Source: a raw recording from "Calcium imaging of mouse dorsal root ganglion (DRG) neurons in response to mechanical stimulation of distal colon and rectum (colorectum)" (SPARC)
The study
The authors record from thoracolumbar and lumbosacral DRGs, ex vivo and still connected to the distal colon and rectum, to characterise how colorectal sensory neurons respond to mechanical stimuli (distension, mucosal shear) and to chemical stimuli (acidic hypertonic solution, inflammatory soup), and where these neurons lie.

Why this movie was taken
It is one of many recordings made across ganglia, mice and stimuli, not picked for its content, and may be uneventful. It shows the L1 DRG of a male mouse, 23 weeks, zymosan group (treatment not detailed). From the file name, the stimulus is fluid flow along the colorectal lining; onset is not recorded. "Lyr2" is not explained. VGLUT2 neurons express GCaMP6f (brighter when calcium rises); only a small share of them serve the colon. Widefield. Top: fluorescence, reduced in size. Bottom: same field, aligned, rise over baseline relative to surroundings (black none, white 4%), lightly smoothed. It hides field-wide changes; focus shifts, movement or debris can light it up, and rings or crescents during tissue shifts are probably dust. 175 frames over about 35 s (estimated from this mouse's other recordings), one in 12 kept, so brief events may be missed. Scale not recorded.

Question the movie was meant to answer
Do any neurons in this ganglion change their calcium signal during the recording with mucosal shear, and if so, where and when?

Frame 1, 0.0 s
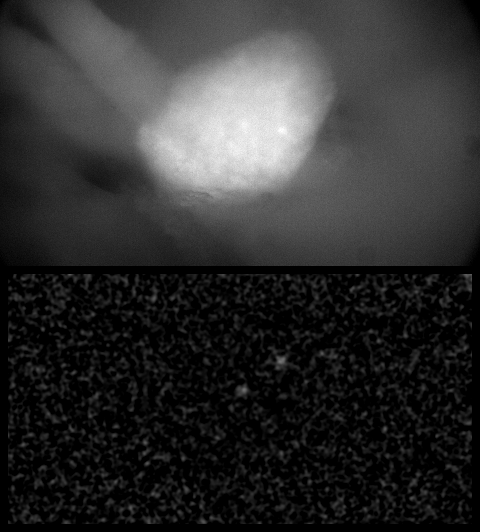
The L1 dorsal root ganglion is a packed cluster of sensory cell bodies, seen here as a bright oval joined to a paler trunk of nerve or root. Each neuron sends one axon that splits toward the periphery and the spinal cord. Only a small share innervate the colorectum, and at thoracolumbar levels these fibres are known to travel mainly in the splanchnic nerves. Flow along the mucosa should deform their endings, open mechanically gated channels and, if threshold is reached, fire action potentials. Spikes invading the soma open voltage-gated calcium channels, and GCaMP6f brightens within tens to hundreds of milliseconds, then fades over roughly a second after a brief burst.

The ganglion is mostly quiet now, but two soma-sized spots already sit weakly above baseline. The one nearer the centre coincides with a modestly bright cell in the fluorescence view; the other has no distinct bright cell at its position. Both could be neurons with ongoing firing or the tail of an earlier response, although a slight focus difference could also contribute. The brightest soma shows no clear rise, so its glow probably reflects high resting calcium or indicator expression. Shear onset is unknown, so neither spot can yet be tied to it.

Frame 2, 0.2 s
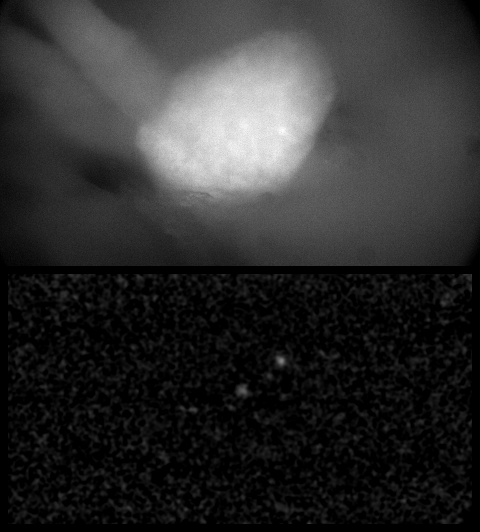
The two neurons that began above baseline stay raised, so their somata probably still hold extra calcium. Both signals keep the same positions and roughly the same strength. The one farther from the ganglion's centre looks more compact and stands out better, but mainly because the background flicker has dropped, so this is not evidence of new firing.

This persistence makes random noise an unlikely explanation. However, 0.2 s is short compared with GCaMP6f decay after a burst, so continued firing and a fading earlier response would look alike. A steady focus offset also remains possible.

Fainter patches elsewhere in the ganglion are no stronger than frame-to-frame flicker, and no additional neuron has clearly responded. If flow is already reaching the mucosa, it has not recruited a visible group of L1 neurons in this interval.

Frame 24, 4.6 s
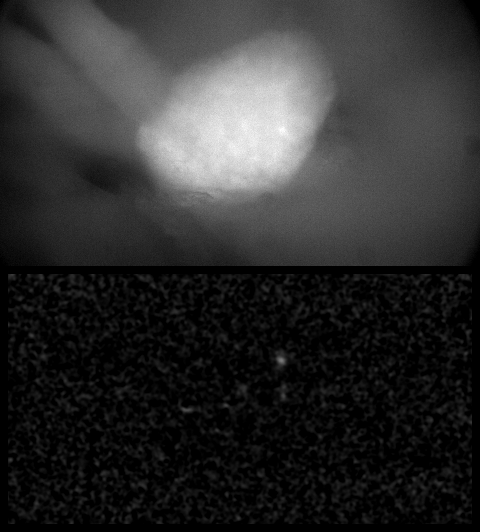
The two raised neurons now part ways. The one nearer the ganglion's centre holds its signal until about 1.8 s, loses roughly half of it by 3.2 s, and then keeps a faint remnant, about 1% in its fluorescence, to the end of this interval. A plateau followed by a drop over a little more than a second fits firing that slows or stops, after which pumps and exchangers clear calcium from the soma; the lingering remnant suggests slow final clearance or a few remaining spikes. A single earlier burst would more likely have faded steadily from the start.

The other neuron stays level throughout, too long for GCaMP6f's decay after one brief burst, so it may still be firing, or its calcium may be clearing very slowly. The ganglion's cell texture keeps the same sharpness while the two diverge, so a focus change is a poor explanation.

The brightest soma shows a faint rise of about 2%, clearest around 1.6–2.4 s; it is larger than a small displacement of this cell would produce, so a slight calcium increase is probable. No clear new response begins, so shear recruitment remains unshown.

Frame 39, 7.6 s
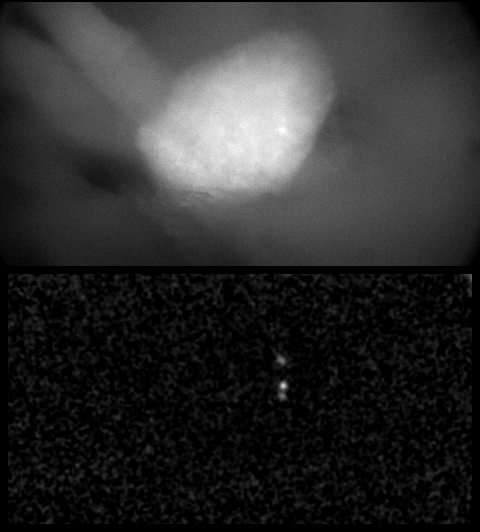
A third neuron now switches on. It lies between the persistently raised cell and the brightest soma, right beside the latter, and goes from barely detectable at 7.2 s to the strongest signal in the ganglion at 7.6 s. A rise within about 0.4 s, confined to one soma-sized spot, fits a burst of spikes opening voltage-gated calcium channels. The tissue appears to shift slightly at the same moment, so the signal needs to last and then decay to be convincing.

The brightest soma behaves differently: its weak rise becomes compact by about 5.6 s and then holds. That persistence makes a real calcium increase, perhaps from low-rate firing, more likely than I suggested earlier, though a small displacement of such a bright cell is still possible.

The long-raised neuron stays up, somewhat weaker. The new onset could be a response to shear, but without flow timing it could equally be spontaneous firing; these cells' targets are unknown.

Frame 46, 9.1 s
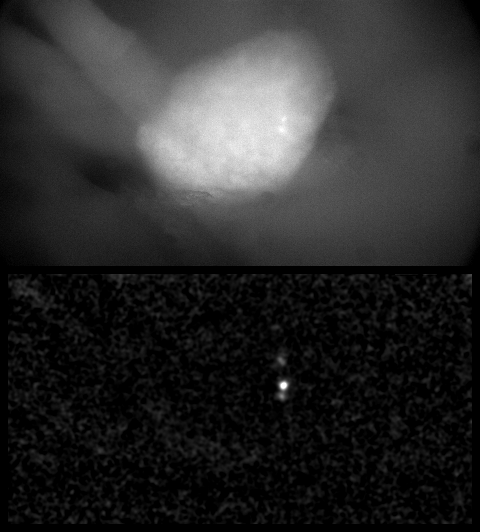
The third neuron keeps loading calcium and is now clearly responding. Its signal climbs past the display's 4% ceiling by about 8.0 s, and its soma emerges in the fluorescence view as a distinct bright spot beside the brightest soma. In that view the rise is complete by about 8.2–8.4 s and then levels off near 8% above its earlier level. A signal this local, held at one fixed position, makes the small tissue shift an unlikely cause.

I earlier suggested a burst, but with a level plateau and no decay, continued firing fits better: calcium entering through voltage-gated channels with each spike now roughly balances removal by pumps and exchangers, although indicator saturation could also flatten the top.

The long-raised neuron weakens a little more, and the brightest soma holds its modest rise. That soma does not step up when its neighbour switches on, so light scattered from the neighbour contributes little and there is no sign of coupled activation. Recruitment remains confined to the third neuron. That could suit a sparse shear-sensitive afferent, but spontaneous firing is not excluded.

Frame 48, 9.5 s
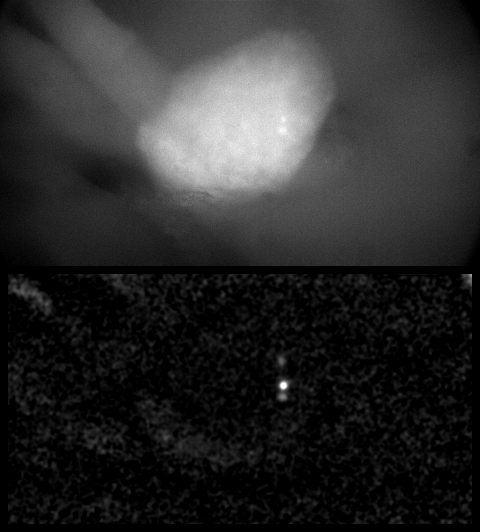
The third neuron keeps its calcium high and level, near 8% in its own fluorescence, with no sign of recovery about 2 s after onset. Continued firing remains the best reading, although slow calcium clearance after an intense burst could contribute. The brightest soma beside it holds its modest rise, and the long-raised neuron stays weakly up, still slowly declining.

Diffuse brightening appears in the rise map from about 9.1–9.3 s along the ganglion's lower margin and in a band of tissue beyond the nerve trunk. It is not calcium. The whole field actually dims at this moment, by nearly the same amount in the ganglion and in the empty surroundings, while the cell texture stays just as sharp. A loss of stray light fits that, and movement, focus change or any neuronal response do not; comparing each place with its surroundings then leaves broad false rises. Because the dimming is shared, it does not alter the reading of the third neuron. No further neuron is recruited.

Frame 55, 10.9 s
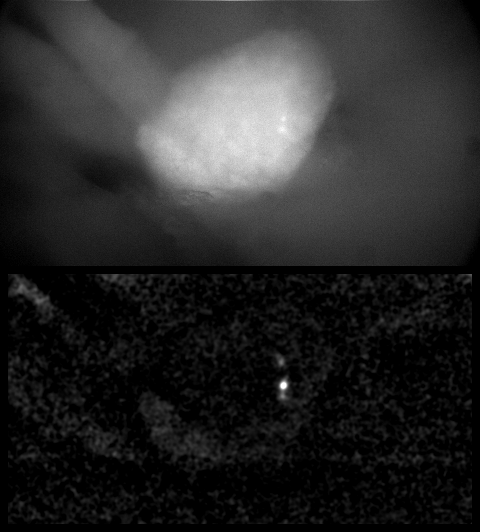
The third neuron still holds high calcium, now more than 3 s after switching on. Its fluorescence stays level at about 8% in the same place, so no partial decline is hidden above the display ceiling. One brief burst would usually have begun to fade by now, so continued firing, which keeps calcium entry in step with removal, is the likeliest cause. If shear drives it, the ending is not adapting quickly, but flow timing is unknown.

The brightest soma keeps its modest rise of about 2.5% and the long-raised neuron stays near 3%. Their outlines look ragged in the rise map only because the false diffuse signal around them strengthens as the field-wide dimming deepens to its lowest point near 10.9 s. Cell texture does not soften, so neither focus drift nor altered firing is needed to explain it. The faint tail beside the third neuron belongs to the same diffuse signal and is not calcium entering its axon. No additional neuron is recruited.

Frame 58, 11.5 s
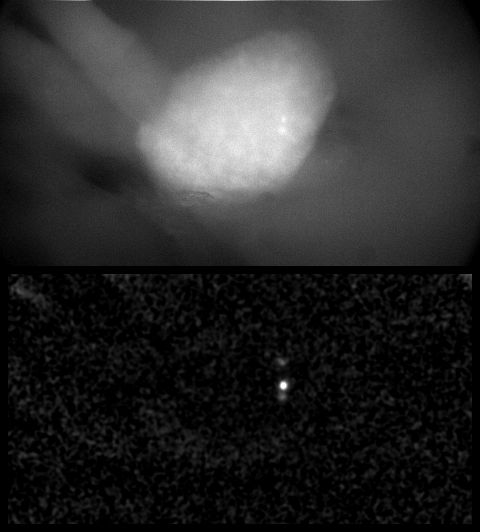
The third neuron keeps its calcium high while the field-wide dimming reverses, which strengthens the case that its response is real. Between 11.1 and 11.5 s the false diffuse rise along the ganglion's lower margin and nerve entry mostly vanishes as brightness returns across ganglion and surroundings alike, yet this soma stays compact and level at about 8%, almost 4 s after onset. Sustained firing still fits best; slow clearance alone should by now have produced a visible fall.

The faint tail beside it disappears with the diffuse signal, as expected if it was never calcium in an axon. The brightest soma's modest rise regains a rounded outline, and the long-raised neuron stays weakly up, near 2.5–3% in its fluorescence, with an irregular outline that says little about firing.

The disturbance lasted about 2.5 s and came and went together across all tissues, so it was a change in background light, not a response of the ganglion. No further neuron is recruited, and a link to shear remains unproven.

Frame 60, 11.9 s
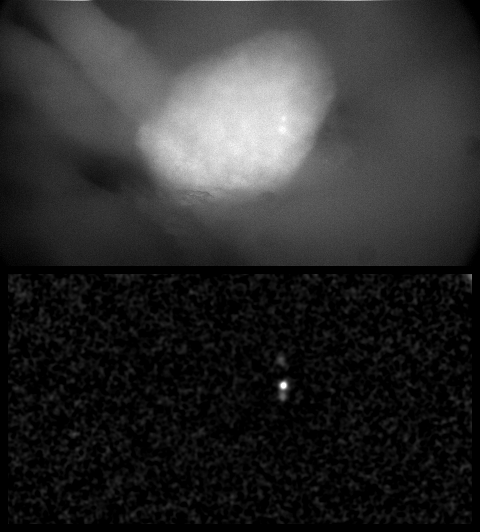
The third neuron holds its calcium high for more than 4 s after onset, with its soma in the same place and its fluorescence still level at about 8%. A plateau this flat points to calcium entry and removal in balance, most simply through continued firing, rather than to slow clearance after a burst that has already ended.

The last of the false diffuse rise sinks into background flicker by 11.9 s because normal field brightness has returned. The dimming therefore left no trace in any neuron: it neither started nor ended activity.

The brightest soma keeps its modest rise and the long-raised neuron remains weakly up, with small changes in outline that are too slight to indicate altered firing. No other neuron joins, so any shear response in this ganglion would still be confined to very few cells.

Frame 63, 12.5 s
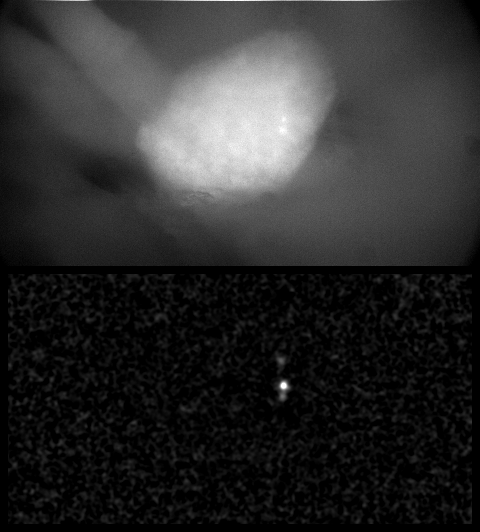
The third neuron still holds high calcium, now about 5 s after it switched on, and nothing else in the ganglion clearly changes. Its fluorescence remains level near 8% in the same place, so recovery has not begun. The longer this lasts, the less a single brief burst can explain it; repeated firing is probably still adding calcium as fast as pumps and exchangers remove it. Saturation of the indicator could hide small variations in that balance.

Both bright cells and the surrounding cell texture are as sharp at 12.5 s as before, so the slightly wider halo around this soma is within frame-to-frame variation and is no evidence of stronger firing or of calcium spreading to neighbours.

The brightest soma and the long-raised neuron keep their weak rises, and the rest of the ganglion shows only flicker. Sustained activity therefore remains confined to very few cells, with no timing evidence yet linking it to shear.

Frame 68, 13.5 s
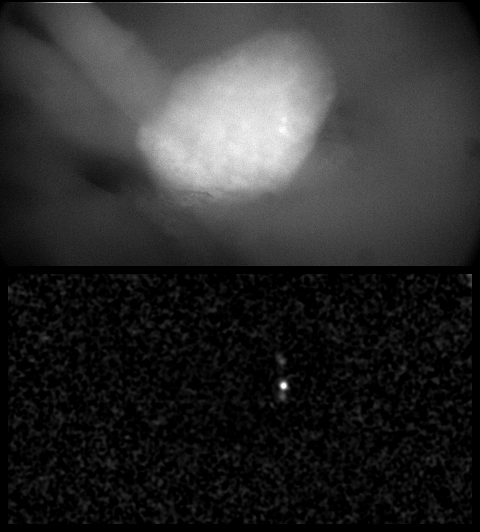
The third neuron begins to lose calcium near the end of this interval, about 6 s after it switched on. The rise map stays at its display ceiling and hides this, but the soma's own fluorescence leaves its plateau of about 8% at roughly 13 s and is near 7% by 13.5 s. Calcium removal by pumps and exchangers has therefore started to gain slightly on entry, most simply because firing has slowed. The drop is small, and most of the load remains, so firing has probably not stopped.

The cell texture is unchanged and the soma holds its position, so neither focus nor movement explains the dip. The brightest soma keeps a modest rise that looks slightly fainter by 13.5 s, and the long-raised neuron stays weakly up but elongated; both differences are too small to show a change in firing. No further neuron joins. If mucosal flow is acting now, it is recruiting no more visible L1 neurons, and the active one may be starting to adapt.

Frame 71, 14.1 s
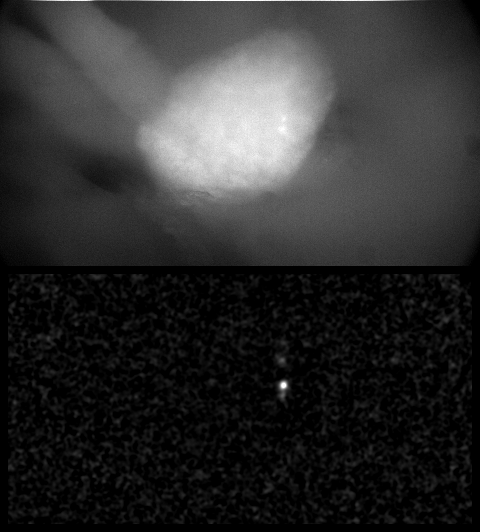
The third neuron still holds much of its calcium about 6.5 s after it switched on, now on a slightly lower level. Its soma stays compact and at the rise map's ceiling, but its fluorescence has settled near 6.7%, down from the earlier plateau of about 8%. A small step down that then holds fits slower firing with calcium entry and removal back in near balance, rather than silence, which should let calcium keep falling.

The brightest soma's weak rise looks less rounded from about 13.9 s, and the long-raised neuron becomes a little fainter. The ganglion shifts by less than a tenth of a soma's width and its texture stays equally sharp, so these outline changes are mostly noise on weak signals; the long-raised neuron's fading continues a slow decline. No other neuron joins. Persistence of the third neuron's signal again favours real calcium, but does not show that mucosal flow is driving it.

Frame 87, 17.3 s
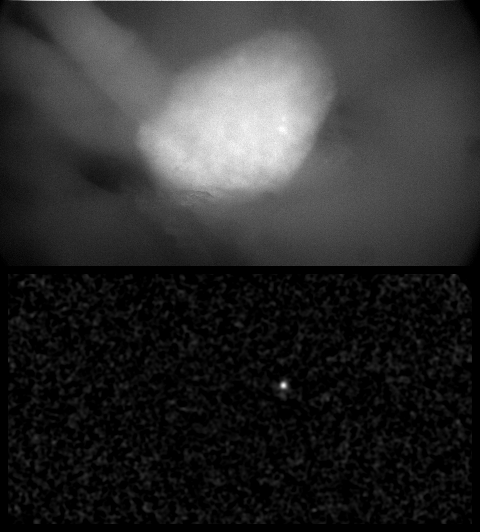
The third neuron's calcium falls further, and the loss becomes visible in the rise map for the first time almost 10 s after it switched on. Its core at the display ceiling shrinks until, by 17.3 s, the soma peaks just below it; in its fluorescence the signal slips from about 6.7% at 14.1 s to about 4.7% at 17.3 s. The soma holds its position and compact shape. Passive clearance would be steepest at first, whereas this fall is slow and uneven, so some firing has probably continued at a decreasing rate while pumps and exchangers gain on calcium entry. Indicator saturation at the top could also have flattened the early part.

The long-raised neuron sinks into flicker in the rise map from about 16.3 s, though its fluorescence is still about 1.5% up and falling slowly. The brightest soma's rise shrinks to a faint trace. Cell texture stays sharp throughout, so a shared focus change does not explain the fading, and calcium is probably returning toward baseline in all three. No new neuron joins. The decline could suit adaptation or the end of flow, but stimulus timing is unknown.

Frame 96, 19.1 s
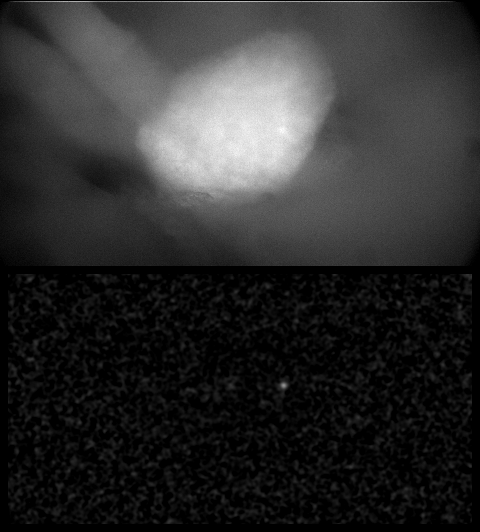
The third neuron keeps clearing calcium, now well below the display ceiling, so its decline can be followed directly. Its signal falls fairly steadily from about 4% at 17.3 s to roughly 2.5% at 19.1 s, and its separate spot in the fluorescence view has largely merged into the surrounding cells. The soma stays compact and in place while the cells around it remain equally sharp, so focus loss does not explain the fall.

The decline is now faster than over the preceding seconds and shows no renewed rise, which suggests that calcium extrusion and uptake into stores clearly outpace entry. Firing has probably become sparse or stopped; a heavily loaded soma can clear slowly after a long train, so the fall does not tell us when the last spike occurred.

The brightest soma's faint rise persists until about 18.1 s, then sinks to background flicker, and no other neuron responds. The ganglion is returning toward quiet, but whether flow ended or the ending adapted is unknown.

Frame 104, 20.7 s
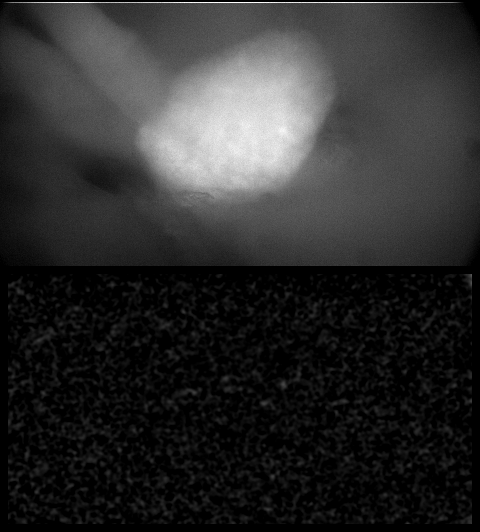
The third neuron is close to finishing its recovery, as pumps, exchangers and calcium stores remove most of the load left by its earlier activity. Its signal halves from roughly 2.5% at 19.1 s to just over 1% at 20.7 s, falling through successive frames at the same position without rebounding, and is now only slightly above background flicker. Continued strong firing is therefore unlikely; the soma has probably fallen silent or nearly so, though isolated spikes could be too small to see here.

A faint, elongated patch appears near this neuron from about 19.9 s, with weak streaks elsewhere in the ganglion and along the nerve trunk by 20.7 s. These do not form a rounded soma and appear in separate tissues, so a slight shift or focus change explains them better than new recruitment. Such a shift might distort the last trace of the third neuron, but its decline began well before. No further neuron clearly responds, and the link to mucosal shear remains open.

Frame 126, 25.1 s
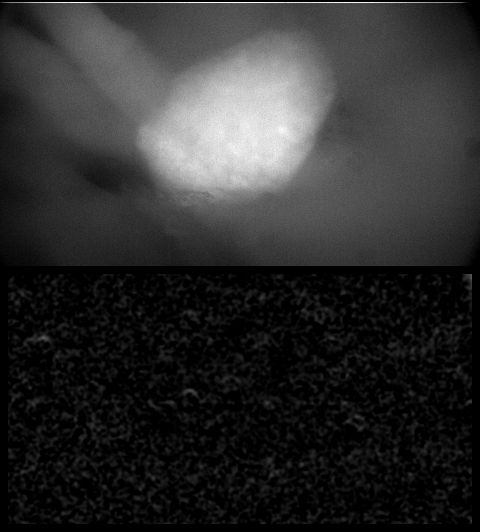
The third neuron has finished clearing its calcium load. The trace just above flicker at 20.7 s is indistinguishable from background by about 21.5 s and does not return through 25.1 s. Pumps, exchangers and stores have brought the soma back close to its starting level, so strong firing has stopped, although isolated spikes could still go undetected. The visible response therefore ran for roughly 14 s, with a fast rise, a long high phase and a decline over several seconds.

The weak elongated patch beside it persists until about 24.3 s, then fades somewhat. It never gains a clear onset or a soma-like profile, so residual displacement remains more likely than a new neuron firing. Faint arcs in the ganglion, on the nerve trunk and outside the ganglion are probably dust displaced by a slight shift.

No other neuron is recruited. The ganglion is quiet again, and without flow timing this could mean that shear ended, the ending adapted or spontaneous activity stopped.

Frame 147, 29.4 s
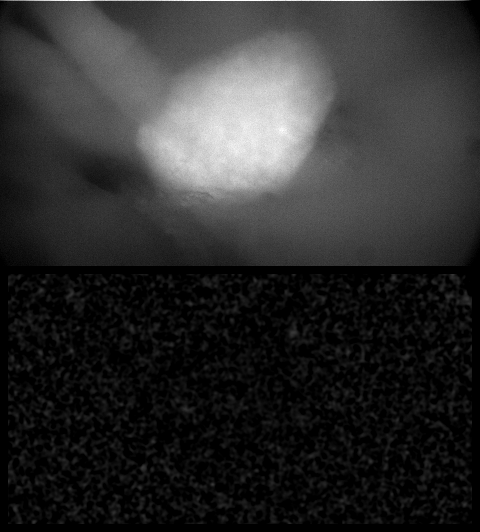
Another neuron now takes up a small calcium load, in a soma-sized spot near the end of the ganglion farthest from the nerve trunk. It is absent at 26.6 s, emerges by 27.0 s, climbs to roughly 1.5–2% by 28.6 s and is only a faint trace at 29.4 s. In the fluorescence itself the step up is abrupt, within about 0.2–0.4 s, and then holds near 2% for about 1.5 s before falling, so a few spikes or low-rate firing probably kept adding calcium over that time, a much weaker load than the third neuron carried. This is a different cell from the long-raised neuron: it lies almost three soma widths farther toward the ganglion's edge, and the long-raised cell stays at its low level meanwhile.

The faint arcs and the elongated patch near the third neuron also vanish by 29.4 s, so the tissue shifted back slightly, which supports displacement as their cause. That shift is only a small fraction of a soma's width, too little to erase this signal, so the fall within about a second is best read as calcium clearance.

The third neuron stays quiet. Its activity and this rise are separated in time, so nothing shows a shared shear trigger.

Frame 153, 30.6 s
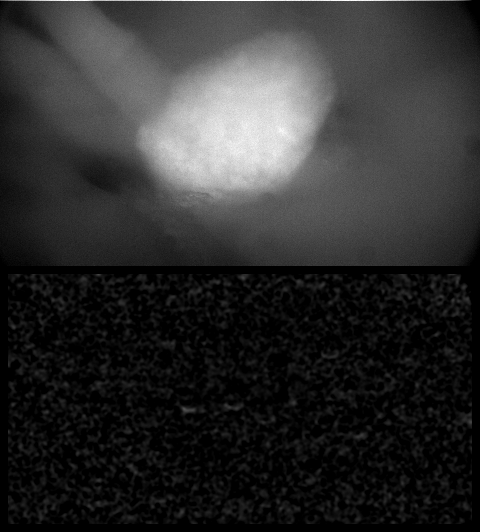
The ganglion is quiet again: the small rise near the end farthest from the nerve trunk finishes fading, and no neuron clearly switches on. Its last trace sinks into flicker by about 30.0 s, as expected if pumps and exchangers have cleared a small calcium load after a few spikes.

Thin arcs reappear from 29.6 s and persist, inside the ganglion and at or beyond its margin. They are crescents rather than rounded somata and span different tissues, so dust displaced by a renewed tissue shift explains them better than firing. The far-end spot does not return with them, which again favours a real calcium fall in that neuron.

The third neuron shows no renewed response. A speck near the brightest soma at 30.6 s is too faint and brief to count as activity. If mucosal flow is continuing, it is driving no detectable L1 response now.

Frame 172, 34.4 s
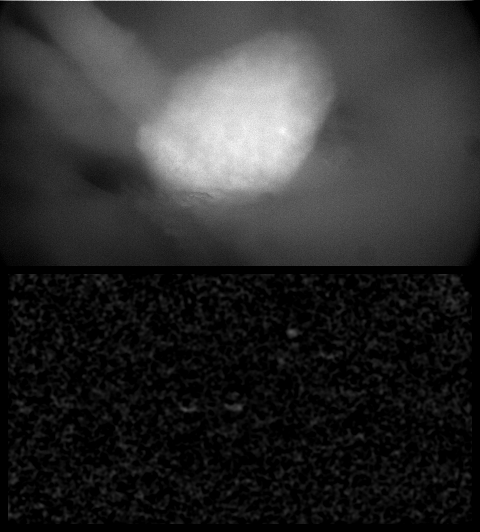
The neuron near the ganglion's end farthest from the trunk takes up another small calcium load and begins clearing it. Its soma is barely above flicker at 32.6 s, becomes a compact, rounded spot by 33.2 s, peaks at roughly 2–2.5% around 33.8 s and falls to about 1.5% at 34.4 s. The climb takes more than a second, longer than GCaMP6f needs for one spike, so several spikes probably added calcium before removal overtook entry, unlike the third neuron's long high phase. The thin arcs stay nearly steady meanwhile, so tissue displacement explains the transient poorly. It sits in exactly the place of the earlier far-end rise, so this is the same cell firing intermittently.

The long-raised neuron, a separate cell, also begins to recover its signal. Its fluorescence climbs slowly from about 31 s to roughly 1.5% above its lowest level, about half of what it showed at the start, although the rise map shows only a faint spot. Slow calcium loading by renewed low-rate firing is probable; this signal is too weak to be certain.

The third neuron stays quiet. The two late rises differ in time course, so they look unsynchronised. Repeated activity could reflect fluctuating flow or spontaneous firing; without stimulus timing, no neuron can be called shear-sensitive.

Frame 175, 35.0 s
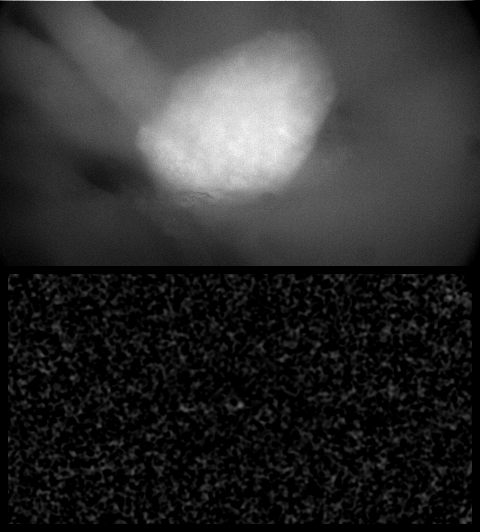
The far-end neuron finishes clearing its second calcium load. Its soma falls from about 1.5% at 34.4 s to a faint trace at 34.6 s and is lost in flicker by 34.8 s. The whole decline from its peak thus took about 1 s, close to GCaMP6f's own decay, so firing probably ended quickly and the small load was removed fast. The displaced-dust arcs are still present at 34.8 s, which argues against the tissue shifting back as the cause of the fall.

The ganglion is not fully at rest: the long-raised neuron keeps its regained signal, about 1.5–2% in its fluorescence, to the last frame, so it has probably resumed low-rate firing. At 35.0 s flicker rises everywhere, and the small bright point left on one arc is too brief to count as firing.

Overall, one neuron beside the brightest soma responded strongly from about 7.5 to 21 s, the far-end neuron fired weakly near 28 and 33.8 s, and the long-raised neuron faded slowly and partly returned. Shear could have driven any of them, but without flow timing spontaneous firing remains equally possible.

